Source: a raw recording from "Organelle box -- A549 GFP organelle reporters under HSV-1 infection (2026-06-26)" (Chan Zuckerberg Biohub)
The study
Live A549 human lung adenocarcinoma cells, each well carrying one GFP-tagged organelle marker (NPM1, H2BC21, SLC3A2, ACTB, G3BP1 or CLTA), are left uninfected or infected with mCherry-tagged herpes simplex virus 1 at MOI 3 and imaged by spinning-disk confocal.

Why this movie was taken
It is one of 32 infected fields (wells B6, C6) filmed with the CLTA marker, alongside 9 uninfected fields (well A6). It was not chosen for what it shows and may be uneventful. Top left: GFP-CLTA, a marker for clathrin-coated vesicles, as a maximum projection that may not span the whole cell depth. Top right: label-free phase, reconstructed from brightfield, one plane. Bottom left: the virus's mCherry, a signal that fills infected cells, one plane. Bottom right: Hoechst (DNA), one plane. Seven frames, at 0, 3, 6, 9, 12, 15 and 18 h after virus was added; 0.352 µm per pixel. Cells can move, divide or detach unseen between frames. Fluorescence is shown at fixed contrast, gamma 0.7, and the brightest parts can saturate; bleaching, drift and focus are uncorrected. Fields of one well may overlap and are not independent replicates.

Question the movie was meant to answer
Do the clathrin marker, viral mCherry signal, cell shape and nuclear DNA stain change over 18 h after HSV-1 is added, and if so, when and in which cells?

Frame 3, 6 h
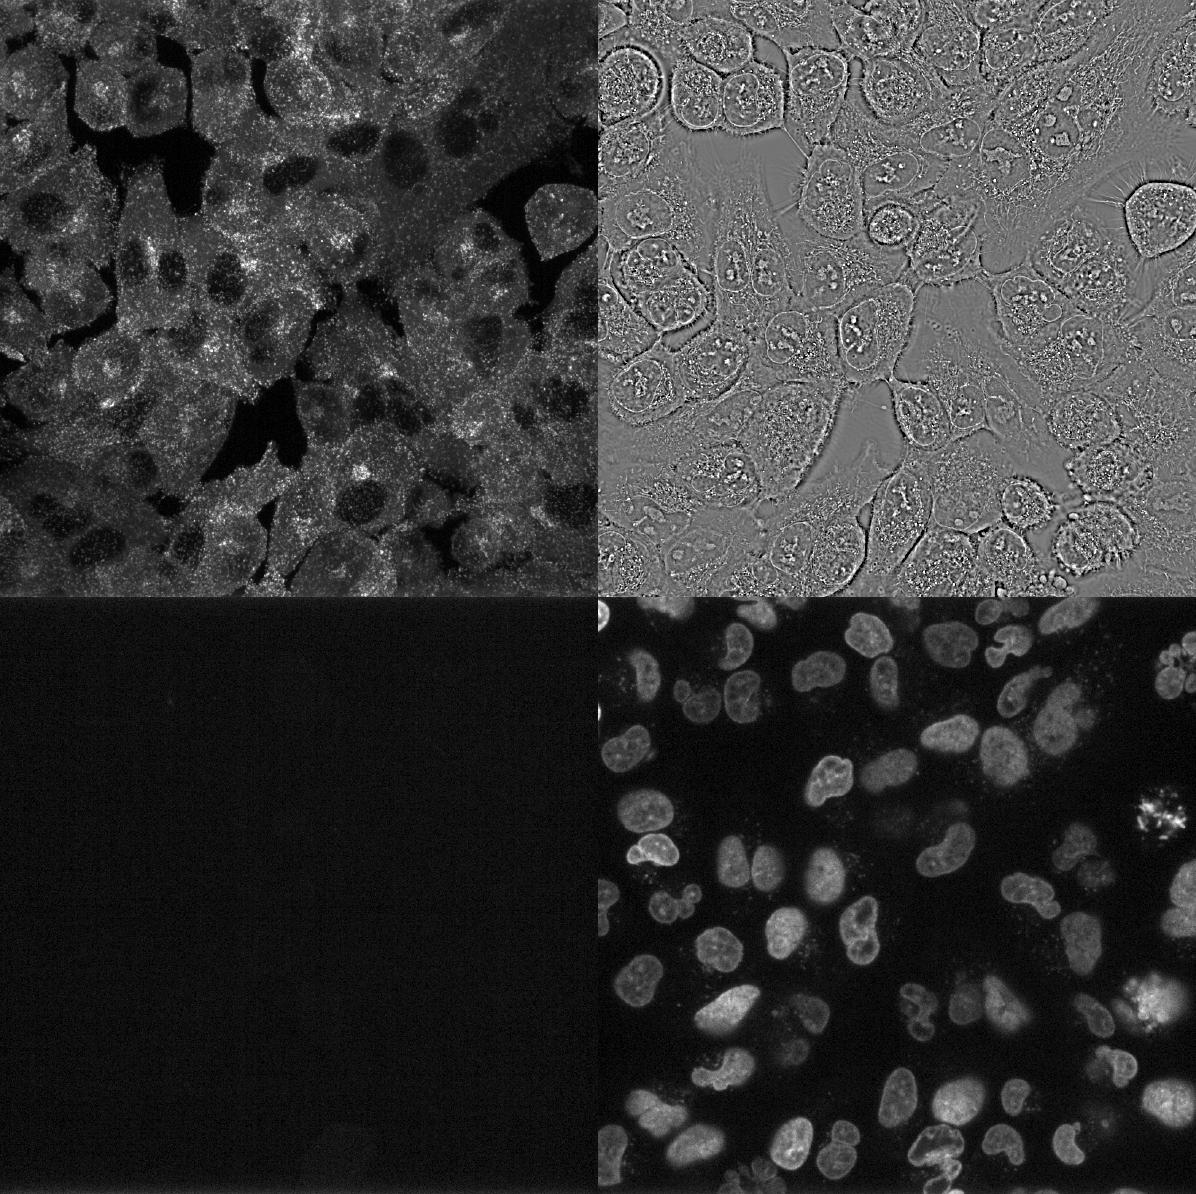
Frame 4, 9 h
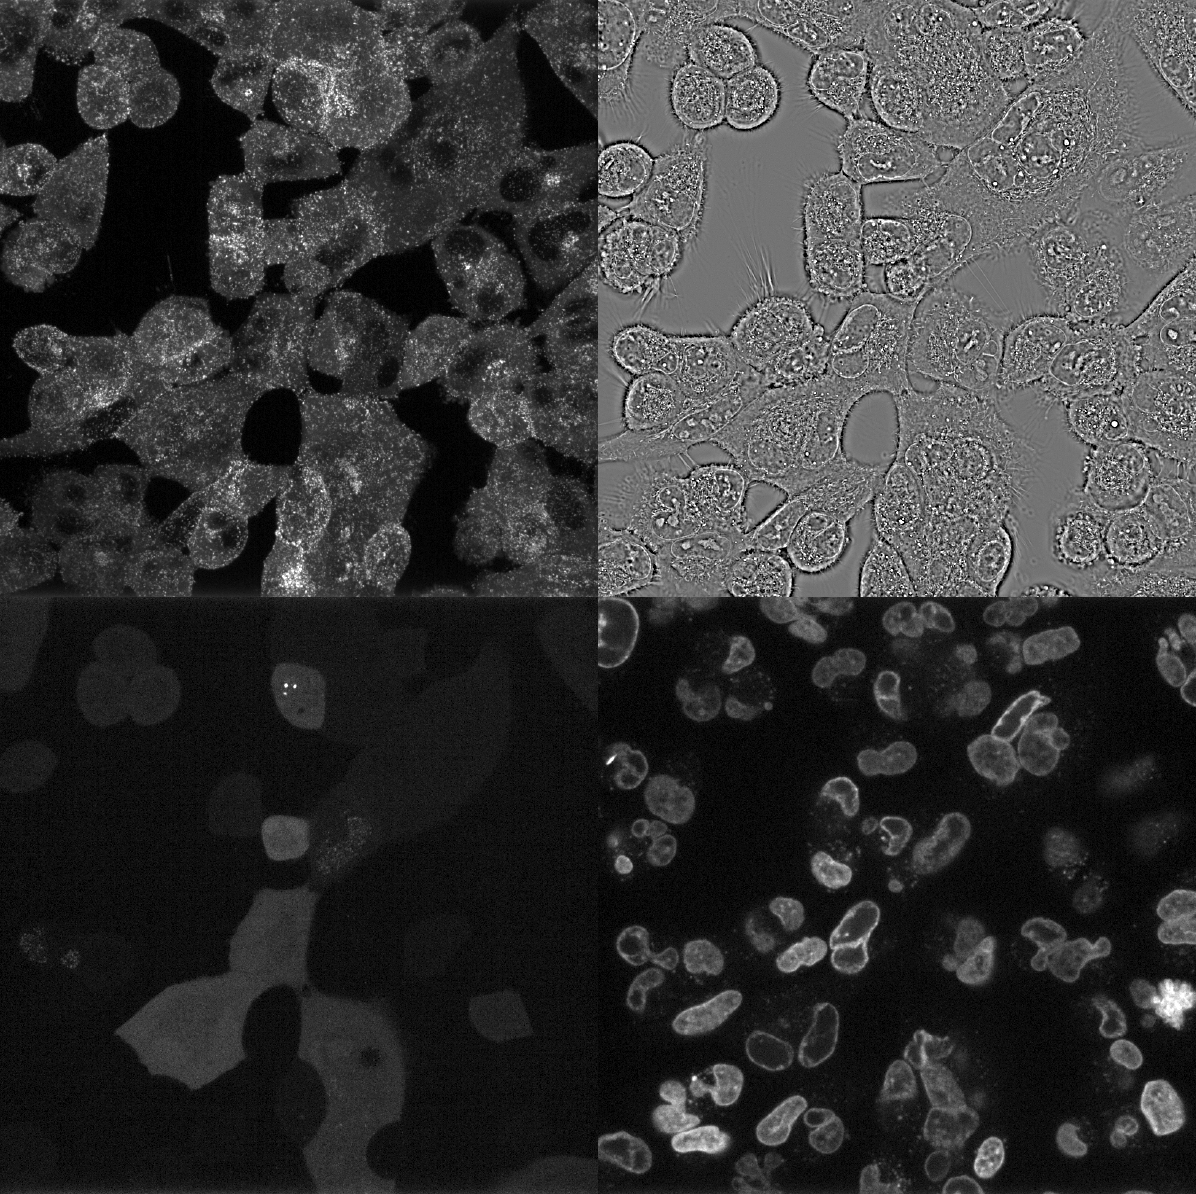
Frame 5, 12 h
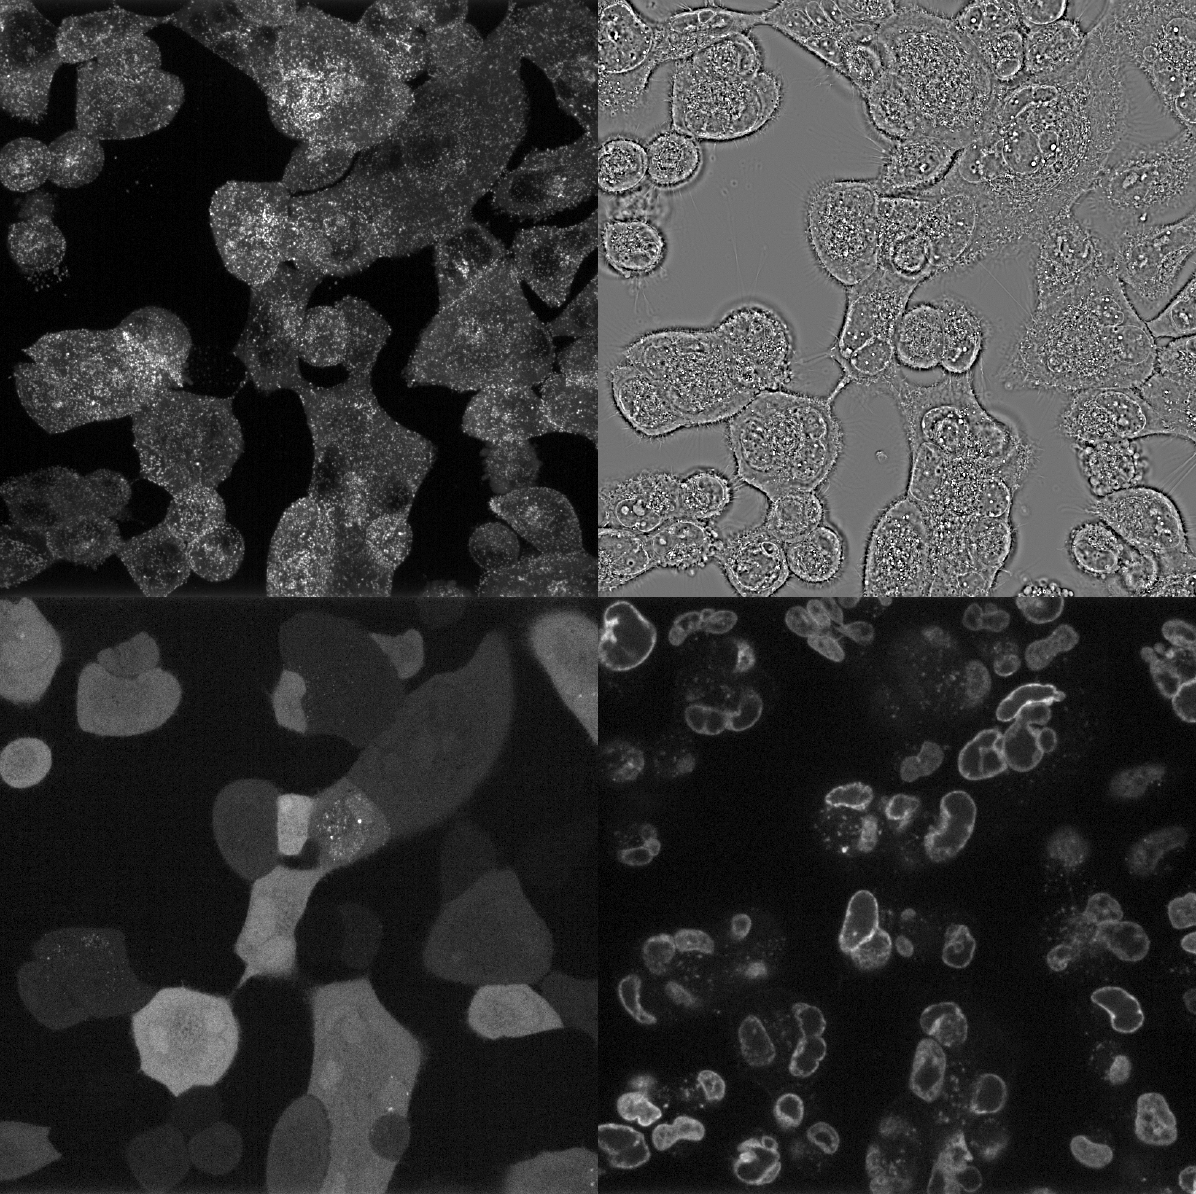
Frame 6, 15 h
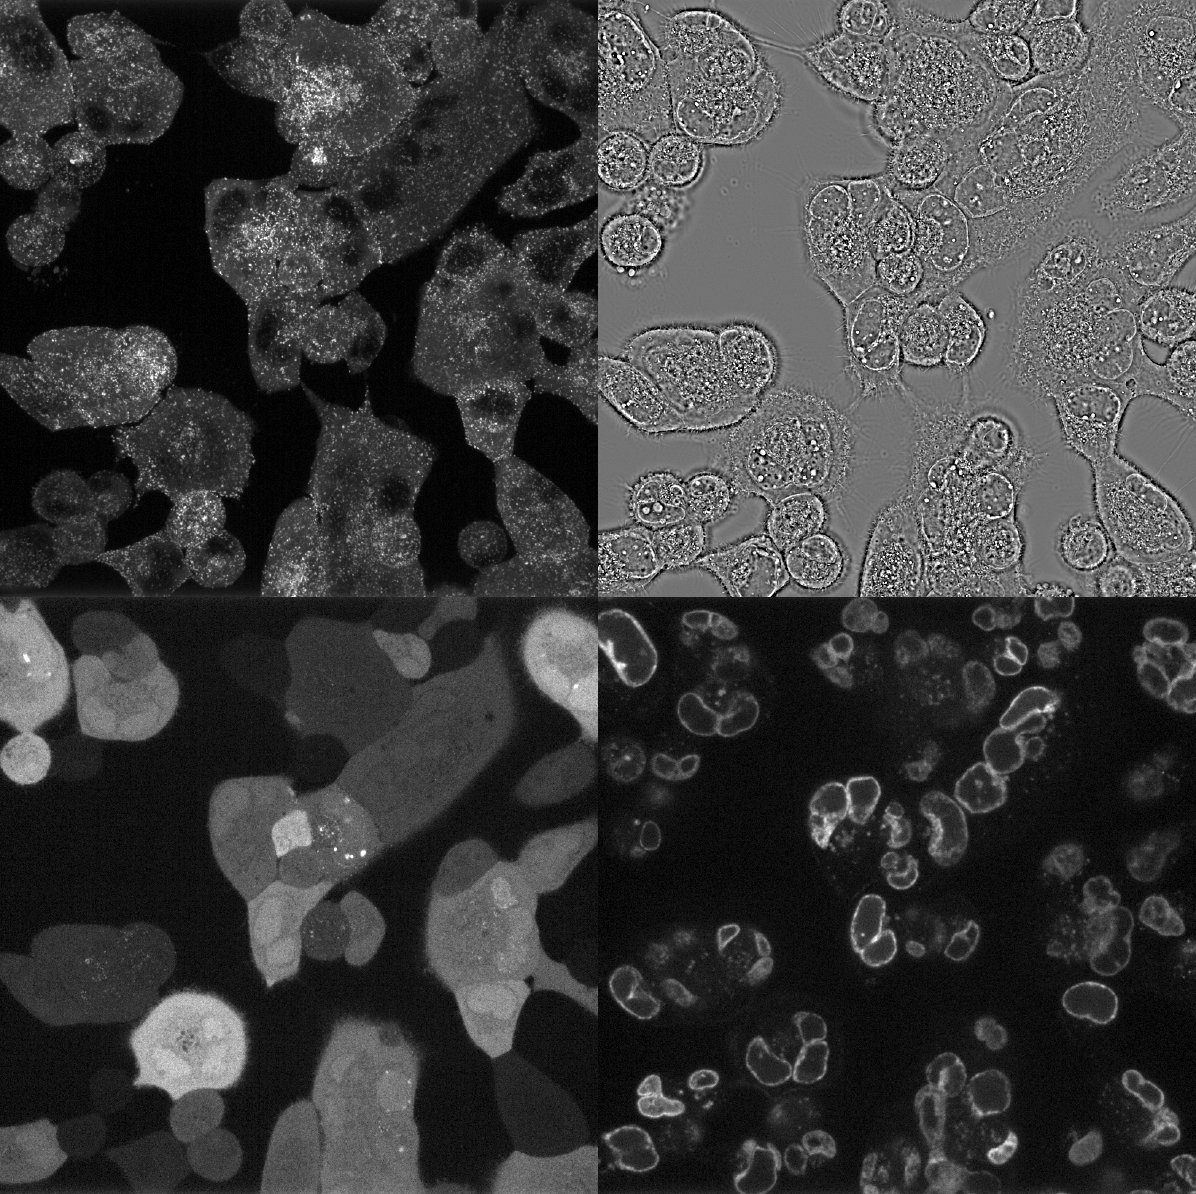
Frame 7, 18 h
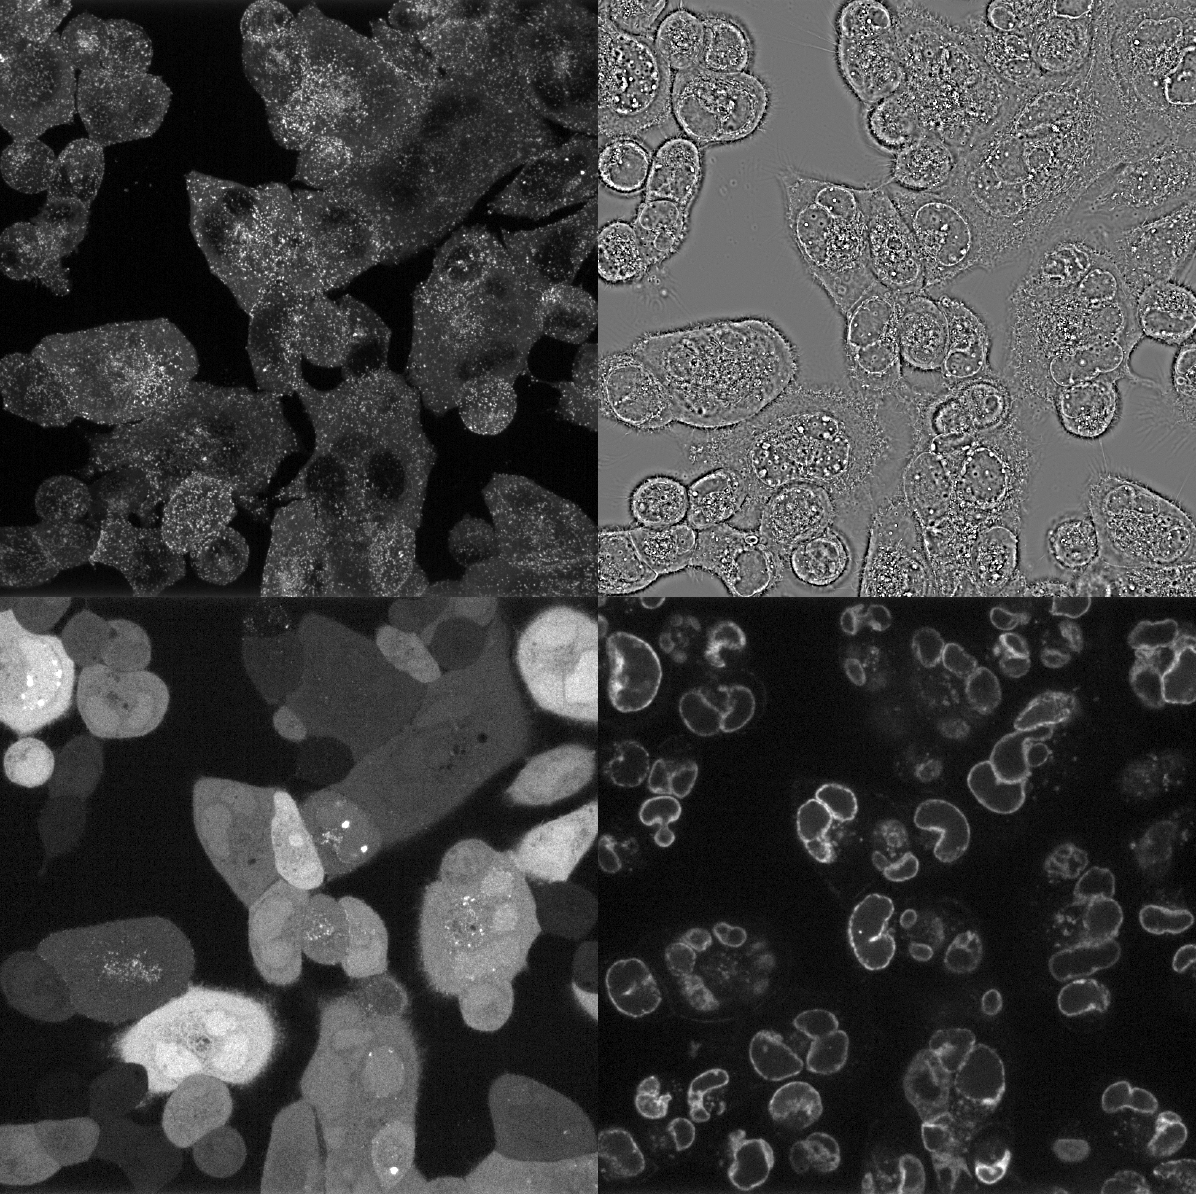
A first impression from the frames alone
MCherry foci appear before much diffuse mCherry and then coarsen from many faint dots to a few very bright ones. Seen: at 9 h this cell holds a cloud of small faint puncta while its diffuse mCherry is barely above background. At 12 h the dots are more distinct, and at 15-18 h they are fewer and much brighter. Foci therefore do not wait for a high soluble concentration, which argues against simple overexpression aggregates. Inference: the cell may have taken up mCherry-bearing material or debris from the bright neighbour into endosomes that fuse into lysosomes, it may be sorting viral protein to membranes, or condensates may be ripening. Foci also appear beside nuclei in other cells by 18 h, so the process may be general, with this cell the earliest example.

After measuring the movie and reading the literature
Viral dots start inside nuclei and grow bright
In this herpes-infected cell the virus's red protein first appears as a fine spray of dots inside the nucleus and, hours later, as a few bodies 2-3 micrometres wide, which resembles published behaviour of labelled viral capsid protein more than material taken up from a neighbour, although the label's identity is not given.

What cannot be tested comes first: the record does not name the tagged viral protein, no capsid stain exists, and frames are 3 h apart in one plane. Mechanism is therefore inferred.

The first reader saw faint mCherry dots at 9 h become a few bright ones by 15-18 h, and suggested uptake from a neighbour, sorting to membranes, or ripening condensates.

The dots are real, but their place changes the reading. At 9 h the cloud lies inside the cell's kidney-shaped nucleus: 24 objects within it, 2 maxima in a surrounding band. No cloud was seen at 6 h. By 15-18 h the nucleus holds bodies about 2.4-3.1 µm across, with peaks at least six times those at 9 h; the display saturates. From 12 h a separate patch sits in the cytoplasmic hollow. Growth of bright bodies is secure. Loss or fusion of small dots is not: the 9 h pattern, added to later images, is hidden by the diffuse signal and noise.

The sequence recurs, imperfectly. In four infected fields, by eye, 10 cells had a fine cluster at 9 h; 7 were clearly nuclear, and large bodies followed in 9. One cell formed none, and 3 others already had large bodies at 9 h. Pooled 9 h foci were enriched in nuclei in both B6 fields but in neither C6 field, so a nuclear start holds for individual cells, not for every focus. Two of two uninfected fields were blank. Diffuse level did not predict granularity at 9 h, so foci need not await high soluble signal; that does not exclude aggregation of a tagged protein.

A nuclear start makes endosomal uptake a poor explanation for this cell's early dots. The best account is a tagged virion protein assembling in the nucleus, most likely VP26. The nearest paper opened shows HSV-1 VP26-mCherry marking nuclear capsids in chromatin-empty regions at 4-12 h. Tagged VP26 also forms nuclear aggregates, and assemblons become prominent at 16 h. A review separates small nuclear puncta, capsids, from large assemblons, with mCherry among the tags, though mCherry aggregates relatively little. Those aggregates are regarded as dead-end products and may be promoted by the tag.

Against this, most mCherry-positive cells stay smooth and another viral fusion remains possible. What is left is the same-cell timing in A549 and the split between cells. Naming the construct, and z-stacks every few minutes ending in a capsid stain, would settle it. As a finding, it mainly warns that this mCherry may not be a plain cell-filling reporter.

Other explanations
1. Uptake of a neighbour's mCherry into endosomes or lysosomes, for the early dots of this cell: about 5%. Against: dots lie inside the nuclear outline (24 objects against 2 maxima outside), and the far-left cell has dots with no adjacent bright cell. Not excluded for later cytoplasmic patches or for non-nuclear foci in C6.
2. A tagged non-capsid nuclear or tegument protein: about 20%. For: nuclear start, unnamed tag, cytoplasmic foci too. Against: few, compact, phase-bright bodies do not look like filling replication compartments (inference).
3. Free mCherry aggregating: about 8%. For: diffuse fill of whole cells. Against: dots at low diffuse level; brighter cells often smooth.
4. Autofluorescence, bleed-through or focus creating the foci: about 2%. Against: no cloud in this cell at 6 h, 2 of 2 controls blank, no consistent GFP enrichment. A single plane and 3 h gaps do affect counts and could mimic part of the apparent coarsening.
5. Fusion or ripening versus growth of a few bodies with small dots hidden: cannot be separated.

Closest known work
Nearest: PMC8673650 (opened in passages): HSV-1 VP26-mCherry, Hoechst, spinning-disk, live Vero, 4/8/12 h; nuclear capsid dots in chromatin-empty regions, nearly twofold more from 4 to 8 h. Its Fig 1 caption suggests the early picture. Differs: known tag, separate time points, capsid motion rather than growth of large bodies.
PMC3432071 (opened in passages): tagged VP26 in HSV-1 forms nuclear aggregates depending on tag, cell type and stage, often without capsids; assemblons appear from 6 h and are prominent at 16 h. I found no 3-hourly single-cell series in the passages read.
PMC4664988 (opened): review with PRV FP-VP26 fusions including mCherry, fixed at 6 h; its Fig 5 caption separates smallest puncta (capsids) from large aggregates (assemblons).
PMC2913958 and PMC9147375 (not opened, abstracts only): VP26 mutation with nuclear capsid aggregation; replication compartments as condensates.
Left as new: only the same-cell timing in A549 and the split between cells with and without foci, neither shown to need a new mechanism.

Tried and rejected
Pooled nuclear enrichment of 9 h foci as proof for all fields: passed in 2 of 4 fields (B6), failed in 2 of 4 (C6).
Field-wide detection after 9 h: dark-polarity detections outnumber bright ones in every infected field from 12 h, so late counts were not used.
Population body area over time: masks catch neighbours and merged nuclei (areas over 1,000 px); the medians show no consistent growth, so no population rate is claimed.
First 9 h nuclear mask included the bright neighbour; redone without it.
Granularity score checks uninfected nuclei per frame positive and is only a rough screen.
Test for loss of small dots: uninformative at late times.
Phase match: only 15 h was best at zero shift.

